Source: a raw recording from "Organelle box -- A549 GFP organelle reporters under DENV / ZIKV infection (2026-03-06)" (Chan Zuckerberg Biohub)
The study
Live A549 human lung adenocarcinoma cells, each well carrying one GFP-tagged organelle marker, were imaged in 3D every 6 hours on a spinning-disk confocal, in two uninfected wells, one Dengue-infected and one Zika-infected well per marker.

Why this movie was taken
It is one of 9 fields from Dengue well C1 with this marker, collected for comparison with Zika (well D1) and uninfected (A1, B1) fields; nobody chose it for what it shows. Left panel: GFP-tagged MAP4, a microtubule marker, as the archive's maximum projection, which may not span the cells' whole depth. Right panel: label-free phase of the same field, one plane, reconstructed from brightfield. Four frames, at 0, 6, 12 and 18 h after the first; filming began a few hours after virus was added, dose not given. 0.353 µm per pixel. No channel reports which cells are infected. Cells can move, divide or detach unseen between frames. GFP is shown with gamma 0.7 and fixed contrast, so the brightest parts can saturate; bleaching, drift and focus are uncorrected. Fields of one well may overlap and are not independent replicates.

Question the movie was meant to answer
Do the MAP4 pattern and the cells' number, shape and phase appearance change over 18 h in a Dengue-infected well, and does any change differ from uninfected wells?

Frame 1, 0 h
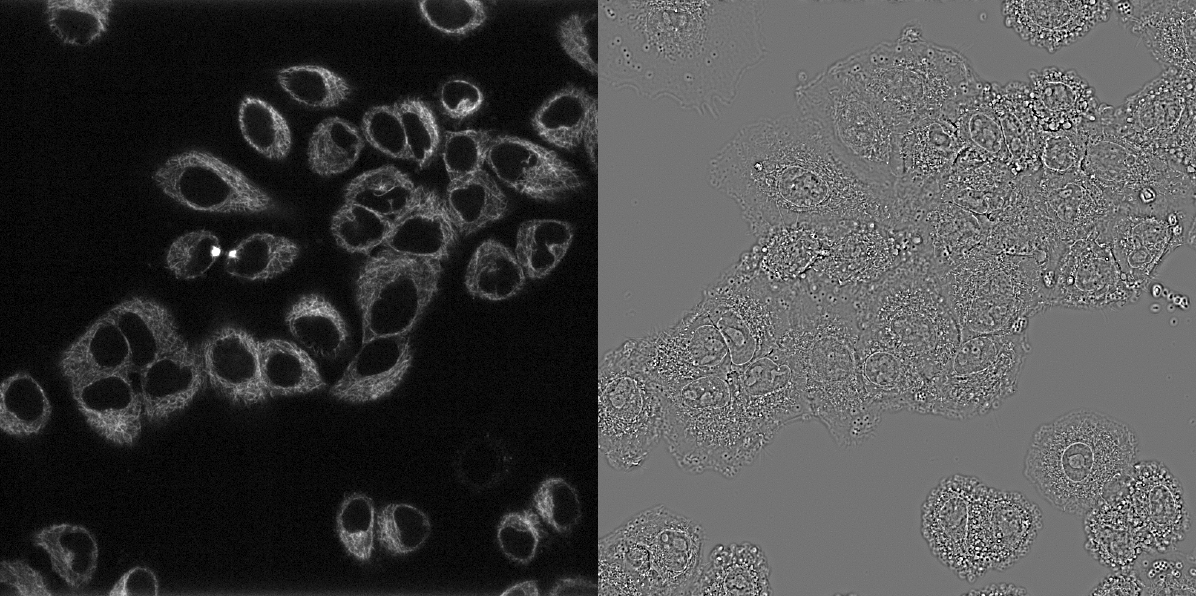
These A549 cells are in an early stage of a possible Dengue infection, and their microtubule networks look intact. MAP4 binds along microtubules and helps stabilise them, so the GFP reports the tracks along which motors move organelles and help position the ER. Dengue replicates on remodelled ER membranes, and in other work it reorganises the perinuclear cytoskeleton. The experiment asks whether this network, or the cells' number and shape, changes over 18 h. No channel shows which cells are infected.

In most cells, fine filaments curve around a MAP4-free nucleus and fan into the cytoplasm, a normal interphase array. Several nuclei are indented by MAP4-positive strands, probably nuclear folds, which uninfected A549 cells may also have. One pair is finishing division: two intense MAP4 spots face each other across a narrow gap, most likely the bundled microtubules flanking a midbody, and both daughters have already rebuilt interphase arrays around their nuclei.

Phase shows cohesive, well-spread islands, with visible nucleoli in many cells and granular cytoplasm. Cell margins reach well beyond the MAP4 signal, probably because the projection misses the thin basal periphery. One well-spread cell is nearly MAP4-dark, which probably reflects low expression or its height rather than microtubule loss. Nothing here is specific to infection.

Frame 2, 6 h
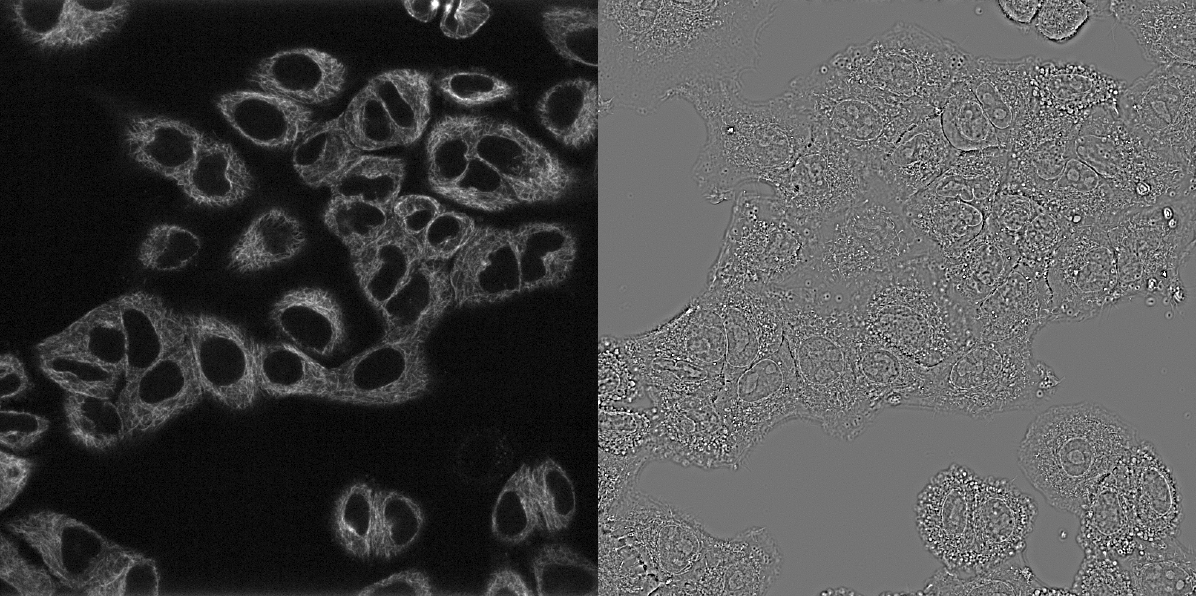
The A549 cells are still cycling, and their microtubule arrays have spread outward with no sign of breaking down. MAP4-lit area rises from about 23 to 33% of the field, the largest gain of any interval so far, while cell-covered area rises less, from about 63 to 70%. Filaments therefore occupy more of the cytoplasm, the opposite of perinuclear collapse. Continued spreading after plating or handling is a likely cause, though the depth sampled by the projection could contribute; MAP4-lit area also rises over these hours in uninfected wells.

The earlier dividing pair has probably completed abscission: the two intense midbody-flanking MAP4 bundles are gone, and two cells near their former position lie farther apart with ordinary interphase arrays. At the upper edge, where one interphase cell stood, two compact daughters now face each other, rounded in phase, with bright MAP4 bundles between them, most likely a late central spindle or midbody. Elsewhere, a pair sits where one elongated cell was, and two small adjoining cells within the island may also be recent daughters, though six-hour gaps hide the divisions and migration could contribute.

The nearly MAP4-dark cell stays well spread, which favours stable low expression. Dengue, if present, has not visibly stopped division or caused widespread rounding; early infection, few infected cells or mild effects all remain possible.

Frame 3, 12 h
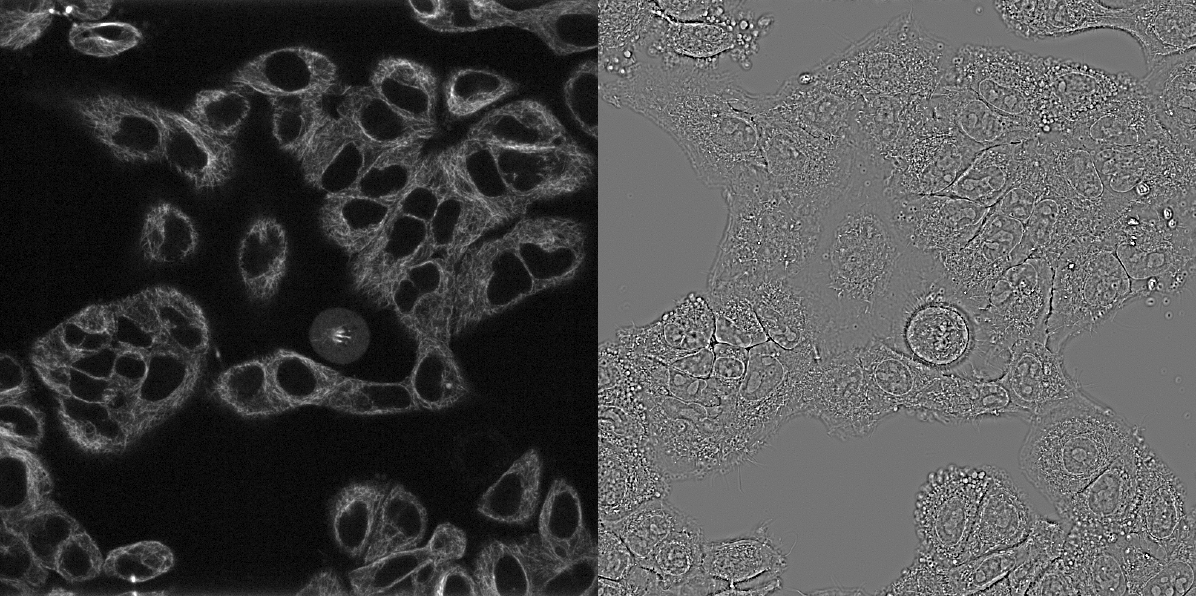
The A549 cells are still entering and completing mitosis at 12 h. One cell has rounded up beside the island to about 21 µm across, probably the interphase cell that lay there at 6 h. Its filament array and MAP4-free nucleus are gone, MAP4 is diffuse, and a few short bundles converge toward one side, most likely part of a spindle. In other work, CDK1 phosphorylation weakens MAP4's microtubule binding in mitosis, which could explain the diffuse pool; mitotic cells in uninfected wells show one too. A single snapshot cannot show whether the spindle is bipolar or delayed.

Two other divisions are probably near their end. Paired bright MAP4 spots at the upper left look like another midbody, and at the lower edge a compact cell has a bright spot facing a second across a phase cleft, probably a third cell pair in cytokinesis. Flatter cells with interphase arrays now occupy the place of the compact daughters at the upper edge, supporting the earlier reading of division, though the frame cuts them off.

The lower-left island now shows about eight MAP4-free nuclear compartments, up from about five, many smaller and with tighter borders, so division probably crowded it, perhaps with inward movement. The MAP4-dark cell stays spread, and its thin margin now meets the main island, linking the lower-right group to the sheet. Interphase filaments remain fine. Nothing here distinguishes infected from uncertainly infected or uninfected cells.

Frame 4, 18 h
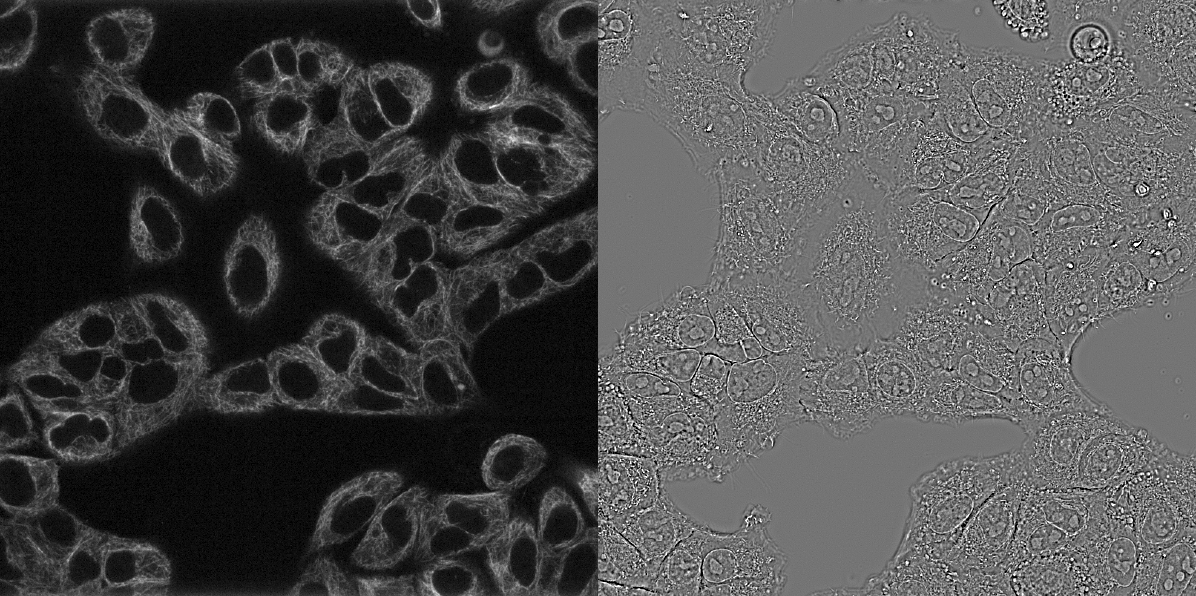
The rounded cell has left mitosis and its place is held by flat interphase cells, so it was not stuck in mitosis. Where it sat beside the row of cells, phase now shows about two extra nuclei, and MAP4 filaments surround MAP4-free nuclei there. That supports the spindle reading and suggests both daughters rebuilt interphase arrays within six hours, though the split itself was not captured. No paired midbody spots are visible in this frame.

At the upper right, a small round cell now sits where the ground was bare at 12 h, against a coarsely granular cell. It is about 14 µm across in phase, against about 22 µm for the earlier mitotic cell, so less than a third of its volume if both are spheres. Its dim MAP4 forms a spindle-free crescent around a round, MAP4-excluding space. That fits a dying, shrunken or loosely attached cell better than mitosis, and it could have drifted in. One such cell is no sign of Dengue; a round, MAP4-dim cell in an uninfected well broke into blebs.

In the upper island, several small MAP4-free compartments are separated by thin strands, probably a lobed nucleus or crowded nuclei. Deep folds in others were already present.

Elsewhere arrays stay fine and extended. The MAP4-dark cell is still dark, but a brighter neighbour now crowds or overlaps its side. Over 18 h, division, spreading and migration probably account for most changes.

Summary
These A549 cells keep an interphase microtubule network while they divide, spread and pack into a tighter sheet. MAP4 binds along microtubules, which serve as tracks for organelle transport and as scaffolding around the nucleus. At 0 h, fine filaments surround MAP4-free nuclei, and one pair retains bright bundles, probably flanking a midbody. By 6 h those bundles are gone, two interphase cells lie near that position, another pair at the upper edge looks newly divided, and MAP4-lit area has grown from about 23 to 33% of the field. By 12 h one cell has rounded, with diffuse MAP4 and short bundles that are probably part of a spindle, and two other pairs probably have midbodies. The lower-right group has also met the main sheet. By 18 h flat interphase cells with extra nuclei occupy the mitotic cell's place, consistent with completed division. A small round cell at the upper right is more likely dying or loosely attached than mitotic. MAP4-lit area reaches about 41% and cell-covered area rises from about 63 to 80%. Division, migration and spreading probably all contribute; switching between interphase and mitotic arrays explains the most striking changes within single cells.

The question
Partly. Within this field, MAP4 stays filamentous in interphase cells, and the lit array covers a growing share of the cell-covered area, about 36% at 0 h and 51% at 18 h, so there is no general perinuclear collapse. Detected nuclear compartments nearly double, a rough count that misses some nuclei and splits others; cells also cross the field edge, so this is not a growth rate. Three uninfected fields from two wells change in the same direction: MAP4-lit area rises from 18-22% to 31-47%, cell-covered area from 46-57% to 63-82%, and compartments 1.4- to 2.4-fold. They also contain mitoses, folded nuclei, granular margins and a round cell that broke into blebs. MAP4 brightness within the array falls by about 9% here but rises slightly in two other fields of the same Dengue well. No gross difference from uninfected wells is therefore evident, but one Dengue well, unmarked infection and a short window cannot exclude subtle, late or rare-cell effects. In other work, Zika gathered microtubules into a cage around nuclei by 24 h at high dose (PMC10766649); nothing that widespread appears here.

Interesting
1. Several MAP4 envelopes enclose multiple MAP4-free compartments. In the upper-right group at 6 h, phase shows separate nuclei with nucleoli where three cells lay at 0 h, so packed neighbours are likely. The upper-island group at 18 h is less clear: lobed nucleus, multinucleation or crowding. Similar clusters occur in uninfected wells, so they are not evidence of infection. DNA, lamin and membrane labels with full z-stacks would separate these.

2. The 12 h mitotic cell has a large diffuse MAP4 pool and bundles converging toward one side. The diffuse pool also appears in uninfected mitotic cells. A tilted or partly sampled spindle is likeliest; a monopolar or delayed one is possible but less likely, given the interphase cells at 18 h. Confidence is moderate. Imaging tubulin, centrosomes and DNA every few minutes would test this.

3. Lower-right cells have droplet-like granules along their margins at 0 and 6 h, partly retained at 12 h, but by 18 h many there are flatter, smoother and part of the sheet. This could reflect spreading that flattens thick edges, or fewer lipid droplets or vesicles. Uninfected cells show such margins too. Confidence is moderate for the change, low for the cause, since focus and cell replacement could contribute. Lipid-droplet and lysosome dyes with continuous tracking, plus viral-antigen staining, would help.

